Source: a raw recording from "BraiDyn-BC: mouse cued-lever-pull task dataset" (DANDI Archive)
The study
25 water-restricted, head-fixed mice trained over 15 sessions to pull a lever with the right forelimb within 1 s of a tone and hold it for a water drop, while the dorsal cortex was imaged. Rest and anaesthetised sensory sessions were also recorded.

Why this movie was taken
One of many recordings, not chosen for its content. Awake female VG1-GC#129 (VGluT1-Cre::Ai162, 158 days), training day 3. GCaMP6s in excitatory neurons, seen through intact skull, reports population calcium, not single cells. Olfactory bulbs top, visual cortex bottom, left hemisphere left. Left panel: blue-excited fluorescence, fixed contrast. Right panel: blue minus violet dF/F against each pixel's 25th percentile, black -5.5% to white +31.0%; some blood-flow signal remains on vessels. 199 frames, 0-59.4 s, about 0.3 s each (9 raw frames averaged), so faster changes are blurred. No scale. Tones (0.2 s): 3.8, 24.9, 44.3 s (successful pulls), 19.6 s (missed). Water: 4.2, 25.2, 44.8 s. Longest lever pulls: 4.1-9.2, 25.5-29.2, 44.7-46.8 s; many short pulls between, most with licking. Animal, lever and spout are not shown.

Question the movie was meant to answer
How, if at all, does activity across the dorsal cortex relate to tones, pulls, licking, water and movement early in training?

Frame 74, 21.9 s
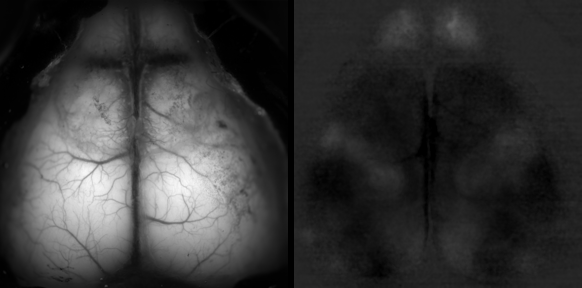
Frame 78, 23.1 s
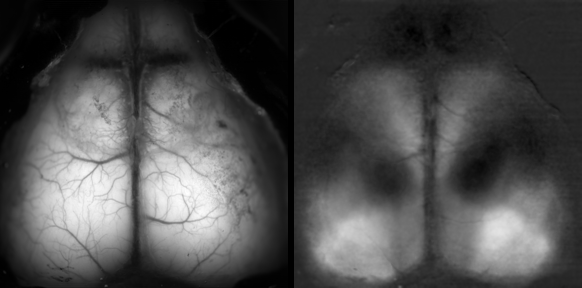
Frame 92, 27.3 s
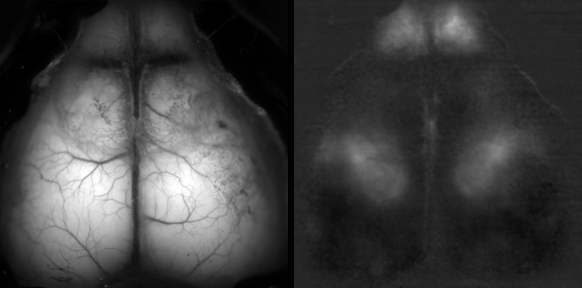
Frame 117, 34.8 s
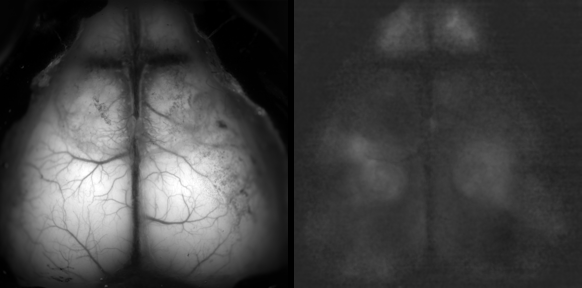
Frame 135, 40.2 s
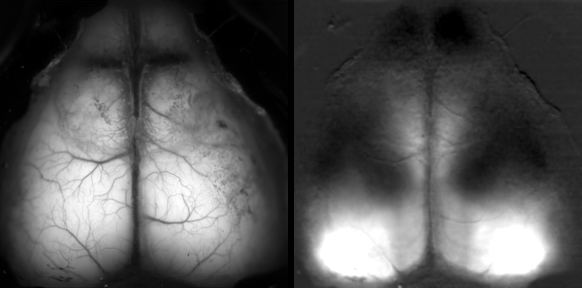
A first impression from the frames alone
Brief frontal-and-posterior bursts recur in stillness and often end in a self-started pull or lick. Seen: excitatory populations in posterior and midline cortex switch on in one or two 0.3 s steps (17.4, 18.6, 23.1, 24.0, 24.6, 42.6, 43.5, 44.1, 50.4, 51.6, 53.7, 54.9 s), often 0.6-1.5 s apart, with limb cortex least engaged and no tone needed. From the earlier analysis: peaks fall just before or at 9 of 13 lick or pull bouts, against about 4 by chance. Inference: a slow rhythm of quiet wakefulness may gate movement onset. Drowsy slow waves, pull preparation, or abnormal events in a GCaMP6 line could also explain it. Bursts at 2.4 and 23.1 s without a pull show that a burst is not sufficient.

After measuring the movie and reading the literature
Brief cortex-wide flashes while a mouse pauses
In one minute of film, one mouse's visual, midline and frontal cortex lit up together 23 times for about half a second, mostly while it moved little, but only 2 of the 12 flashes first listed were followed within 0.6 s by a movement the mouse started itself.

The claim that bursts often end in a self-started movement fails on its own list: 2 of 12 listed bursts, and 6 of 23 detected, are followed by an uncued onset within 0.6 s. The decisive tests of cause (pupil, face video, field potentials, unaveraged frames, whole sessions) could not be run.

The bursts themselves are there. Visual, retrosplenial and medial frontal cortex of both hemispheres brighten together within one or two 0.3 s frames, 23 times in this minute, with median width 0.59 s. Raw blue fluorescence agrees (r 0.91-0.95), the background is flat and the image does not shift. Limb cortex joins, by about 5% on average and 9-13% in five events, from a low baseline. Intervals of 0.6-9 s show no stable period. 18 of 23 peaks fall in the lower-load bins, but two occur inside a pull.

Looking back from onsets there is an association: 8 of 13, and 6 of 10 uncued, have a detected burst 0-0.6 s earlier (null 3.3 and 2.5; p 0.005 and 0.025). It disappears at 0.3-0.9 s (4 of 13, p 0.45; 2 of 10, p 0.79). Looking forward, bursts raise onset probability only for the next 0.3 s (5/21 vs 8/108; then 5/21 vs 21/108). Sensors register a lick or pull after it has begun (inference), so preparation and execution cannot be told apart. Windows were chosen after viewing the data and p values are uncorrected.

None of five other movies repeats the class: 1-3 fast events in awake movies, 5 slower ones in each anaesthetised movie; scaled to each movie's SD, 16 short fast events here against 0-3. The same mouse, still at rest, is four times smoother, though watered and 17 days older. That absence also counts against simple drowsiness.

Could processing make this? Averaging nine frames cannot create synchronous jumps, but hides true width and order. The per-pixel percentile baseline exaggerates dark limb areas. Blue-minus-violet subtraction is not the source, since raw blue shows the jumps. The 59.4 s excerpt limits all statistics.

A low-movement, possibly low-arousal state is the leading account, about 0.45; covert or early movement and abnormal GCaMP-line events remain open (0.27 and 0.2). Mitelut et al. already tied self-started pulls to slow cortical activity, and Shimaoka et al. described bilateral activity in still mice. What is left as new is one mouse's half-second form.

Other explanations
1. Covert movements, or the beginning of the licks and pulls themselves; p about 0.27. For: excess confined to the last 0-0.3 s; barrel jump 8.7%. Against: 13 of 23 bursts have no onset within 0.9 s; load is low; both other task mice show limb-centred rises after onset. Decisive test, face and eye video: not available here.
2. Abnormal large brief events of a GCaMP6 line; p about 0.2. For: >10% dF/F, brief, bilateral, about 0.4/s, short-and-large branch in the prominence-width plot only in this movie, resembling PMC5604087. Against: theirs are strongest anterolaterally and weak or infrequent in visual/retrosplenial cortex, these are reversed; maps and sizes vary; event rate depends on state; 0/7 Slc17a7-Cre;Ai95 mice (but 1/5 Slc17a7;Camk2a-tTA;Ai93); the authors report none in their animals; absent in this mouse's rest clip. Decisive test, 30 Hz width or LFP: not available.
3. Slow rhythm gating movement onset; p about 0.05. For: 8/13 backward count, p 0.005. Against: 2/12 listed and 6/23 detected bursts lead to an uncued onset within 0.6 s; no prediction at 0.3-0.9 s; no rhythm; 13 onsets, one minute.
4. Motion, light leak, haemodynamics or display; p about 0.03. Against: checks and the speed of rise. The violet channel alone was not available.

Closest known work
Nearest for the movement claim: PMC9671502 (Mitelut 2022; opened, passages). Same: self-initiated water-rewarded lever pulls under widefield calcium imaging fall at narrow phases of slow activity. Differs: power mostly 0.2-0.6 Hz, limb cortex up to 10 times visual, lead of seconds; here half-second posterior-led events and <=0.3 s.
Nearest for the events: PMC6510533 (Shimaoka 2019; opened, passages). Same: bilateral spontaneous activity over dorsal cortex in mice holding still, strongest near the midline, not affecting detection behaviour. Differs: 2-7 Hz analysed, movement initiation not the test.
PMC5604087 (Steinmetz 2017; opened, passages). Same: size, brevity, symmetry. Differs: anterolateral map; Ai162 not in the genotypes listed.
PMC10089924 (opened, passages): low arousal with bi-hemispheric low-frequency synchrony in mouse visual cortex; not a widefield map.
PMC9653484 (not opened, abstract): occipital and retrosplenial activation in REM sleep.
PMC12894671 (not opened, abstract): 5 Hz bouts shared by visual and retrosplenial cortex in awake mice; too fast to resolve here.
Left as new: only the frequent half-second visual-midline-frontal form during task pauses, in 1 of 6 movies.

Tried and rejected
Shift, duplicate, clipping, background and raw-blue checks: no artefact found. Three thresholds, four windows, two nulls: excess only when 0-0.3 s is included. Autocorrelation: no regular rhythm. Positive control: both other task mice show clear onset-locked limb rises, so alignment works. Same detector, absolute and SD-scaled, in 5 other movies: rare there. Further averaging to 0.6 s: 16 peaks remain, median width 0.88 s, so averaging hides and broadens events rather than making them. Daigle paper on the line: not in the open collection. Searches in checks gave no closer match among titles and openings.

